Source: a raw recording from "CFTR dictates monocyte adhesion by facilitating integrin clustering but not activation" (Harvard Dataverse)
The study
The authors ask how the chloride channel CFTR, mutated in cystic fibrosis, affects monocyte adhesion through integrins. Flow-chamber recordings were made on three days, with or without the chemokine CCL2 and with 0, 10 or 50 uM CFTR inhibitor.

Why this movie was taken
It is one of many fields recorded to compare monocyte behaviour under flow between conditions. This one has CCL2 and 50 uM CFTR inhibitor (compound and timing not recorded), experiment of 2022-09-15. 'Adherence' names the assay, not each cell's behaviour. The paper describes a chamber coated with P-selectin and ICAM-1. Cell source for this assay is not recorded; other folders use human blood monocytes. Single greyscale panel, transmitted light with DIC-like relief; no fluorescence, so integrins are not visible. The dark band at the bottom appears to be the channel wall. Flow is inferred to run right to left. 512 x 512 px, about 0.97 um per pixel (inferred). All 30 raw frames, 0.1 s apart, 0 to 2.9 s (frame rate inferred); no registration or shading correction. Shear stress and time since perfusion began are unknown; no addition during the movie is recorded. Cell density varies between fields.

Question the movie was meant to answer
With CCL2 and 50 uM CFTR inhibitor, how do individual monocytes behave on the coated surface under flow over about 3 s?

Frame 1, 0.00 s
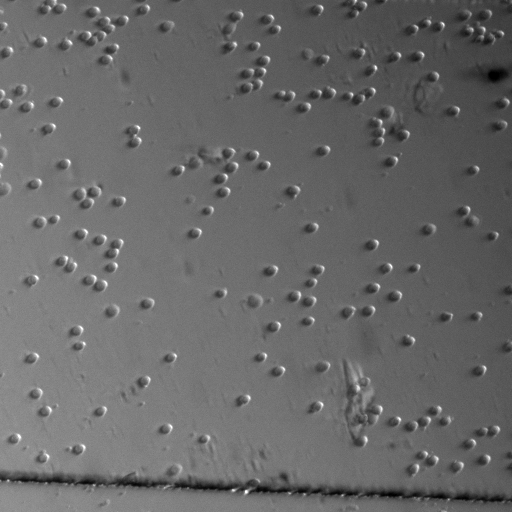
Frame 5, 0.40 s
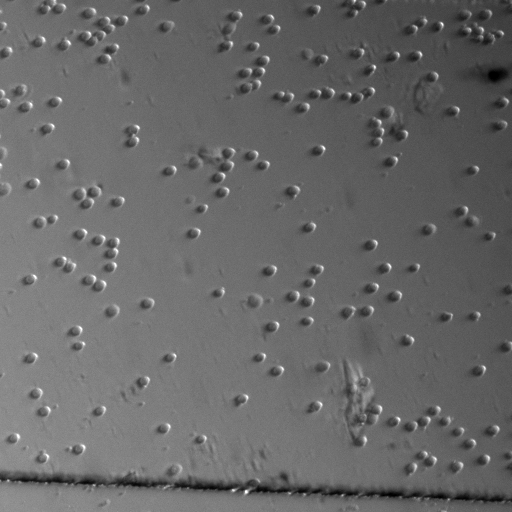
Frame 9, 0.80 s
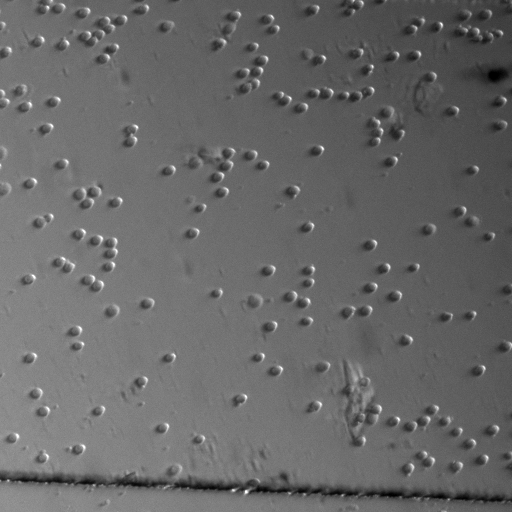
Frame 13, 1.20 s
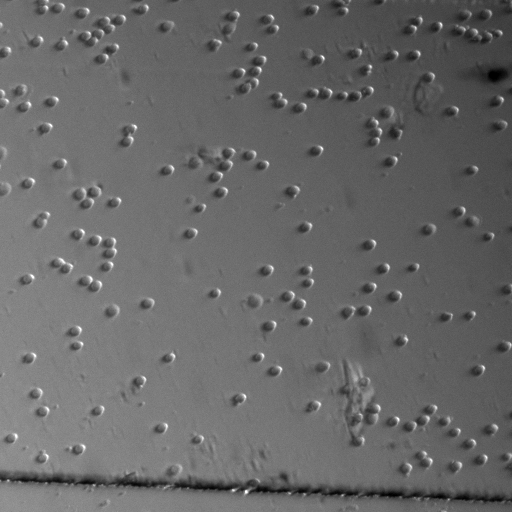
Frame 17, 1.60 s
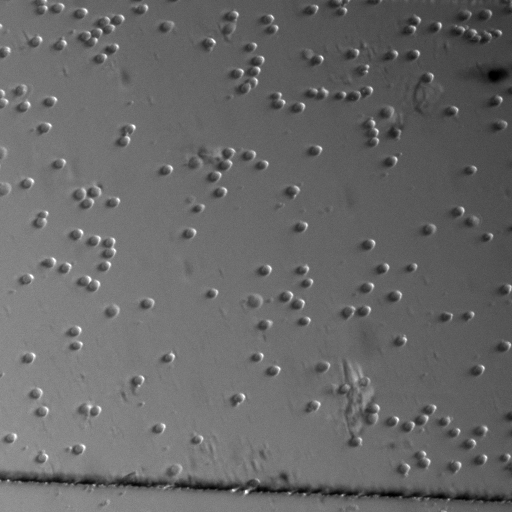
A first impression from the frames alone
The steady creep may be integrin-assisted slow rolling rather than selectin rolling alone. Frames: most cells advance at about 2–5 µm/s, while the released cell travels at about 2 mm/s, so bonds remove over 99% of the motion and most cells move without frequent jumps. Established: in neutrophils, PSGL-1 engagement by selectins can partly activate LFA-1, which then slows rolling on ICAM-1 without chemokine. Inference: the coating contains ICAM-1, so creep could already include intermediate-affinity LFA-1. The earlier note that fields with neither reagent creep at similar speed fits a chemokine-independent process. If so, a test of CFTR that scores only arrest would miss this state. Dense P-selectin alone is an equally simple explanation.

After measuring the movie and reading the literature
Monocytes roll slowly; integrin help cannot be told
Most tracked monocytes in six short movies move slowly downstream at about 2-3 micrometres per second, probably by rolling, but no movie contains the condition needed to show whether integrins help to brake them.

First, what is missing: the claim needs speed without ICAM-1 or with LFA-1 blocked. None of the six movies has this, shear is unknown and integrins are unlabelled. The integrin reading can be neither supported nor refuted here.

A monocyte caught from flow rolls on selectin bonds and may later stop on activated integrins. In neutrophils an intermediate is known: PSGL-1 signalling partly activates LFA-1, which slows rolling on ICAM-1 without chemokine. The first reader suggested the creep here may include it.

The creep is seen. In the main movie 105 of 133 tracked cells move downstream, median 3.0 um/s; 68 of 133 lie within 2-5 um/s. Over six movies 640 of 746 move. Fixed walls, still objects and synthetic cells exclude drift or tracking error. These are single-plane raw frames without averaging or projection; the 2.9 s excerpt cannot create the motion but cannot show whether the cells arrest later, and the 0.1 s interval hides faster bond events and most free flow. Scale and frame rate are inferred.

Several measurements go against the reader's description. Motion fluctuates: 41% of main-movie movers make a step over 1 um, and 24 of 133 cells are still. The 2 mm/s cell depends on an unseen match across frames; the clear hop gives only 0.2 mm/s as a lower bound. Fields are not all alike: no-reagent (3.07, 2.81) matches CCL2 plus 50 uM inhibitor (3.02, 3.01), but CCL2 alone (2.29) and 10 uM inhibitor alone (1.83) are slower, so chemokine-independence is only loosely suggested.

Rolling itself is probable. Against still cells resampled with the same sub-pixel shift, texture changed in 188 of 233 isolated movers; 45 did not, and in three fields the change hardly grew with distance. Deformation could contribute.

Mechanism is inference. Neutrophils in a similar device rolled at 3.1 um/s on P-selectin alone and 1.2 um/s with ICAM-1 (PMC5013657); in HL60 cells LFA-1 mediates this slowing (PMC10164934). The speeds here resemble the first value, but cell type, coating density and shear may differ. I put a detectable LFA-1 share at about 45%, essentially my prior.

The source paper could not be opened; its record shows that rolling was recorded separately. The general mechanism, and the control the reader proposes, are already published in neutrophils. Only monocytes with CFTR inhibition would be new, and that is untested. Decisive test: same monocytes, shear and P-selectin, with and without ICAM-1 or LFA-1 block, each with and without inhibitor.

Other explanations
1. Selectin rolling with no useful integrin share, about 45%. For: 3.1 um/s on P-selectin only in neutrophils, like four of the six fields here. Against: shear, coating density and cell type differ or are unknown, so absolute speed cannot decide; two fields are slower (1.83, 2.29).
2. LFA-1-assisted slow rolling (the reader's idea), about 45%. For: published in neutrophils and HL60 cells. Against: chemokine-independence is predicted equally by 1 and is itself not clean, since CCL2-only and inhibitor-only fields differ from the no-reagent fields.
3. Other adhesion (for example another integrin, or non-specific stickiness), about 10%. No test here.
4. Low shear or dense P-selectin setting the speed. Compatible with 1 and 2; shear unknown.
5. Drift or tracking artefact, <1%: fixed wall and still objects, synthetic check.
6. Sliding or deforming cells instead of rolling: about 10% as the main mode. For: 45 of 233 isolated movers show no texture change beyond control, and in three fields the change hardly grows with distance. Against: 188 of 233 do change.

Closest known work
Nearest: PMC5013657 (passages opened). Human neutrophils, 6 dyn/cm2: P-selectin only ~3.1 um/s; P-selectin/ICAM-1 ~1.2 um/s, no arrest; P-selectin/IL-8 ~3.1; all three ~1.0 before arrest. Same: coating type, slow rolling without chemokine, and the ICAM-1 omission the reader asks for. Differs: neutrophils, known shear, no CFTR. Left as new: only that monocytes might do the same and that CFTR inhibition might spare it, neither shown here.
PMC10164934 (passages opened): ICAM-1 slows rolling on P-selectin; blocking LFA-1, not Mac-1, prevents it. Differs: ATRA-treated HL60 cells, 0.3 dyn/cm2.
PMC9692129 (passages opened): P-selectin activates neutrophil beta2 integrins under flow, locally within sub-seconds. Differs: firmly adhered neutrophils.
PMC4411303 (passages opened): E-selectin 0.50 vs E-selectin/ICAM-1 0.36 um/s in mouse leukocytes. Differs: selectin, species.
PMC3849276 (passages opened): PSGL-1 ligation primes beta2 adhesion of HL-60 cells; its discussion extends PSGL-1's role to monocytes. Differs: no rolling speed in the passages found.
PMC13685610 (passages opened): actin cortex and integrin clustering in monocytes; searching it for flow chamber, microfluidic and P-selectin gave no rolling-speed result.

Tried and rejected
- Energy-peak detection double-counted cells; replaced by a DIC-kernel match.
- Whole-frame phase correlation outside the main movie reported 5-8 px of motion because it follows the cells; still objects were used as the drift control.
- Whole-patch self-correlation did not show rolling (movers 0.97-0.99 vs still 0.99-1.00), because the DIC outline dominates; texture residuals were used instead.
- First texture test lacked a shift control and an isolation rule; the controlled repeat kept the claim but narrowed it to 188 of 233. A first attempt at it returned no output.
- Speed against distance from the side wall, as a shear test: 0.80-1.09 of field median in all bins, no trend. Shear is unknown, so this separates nothing.
- Fast-object detection gave cell steps and no clean free-stream streaks.
- Folders other3 and other4 were present but beyond the five movies allowed and were not read.

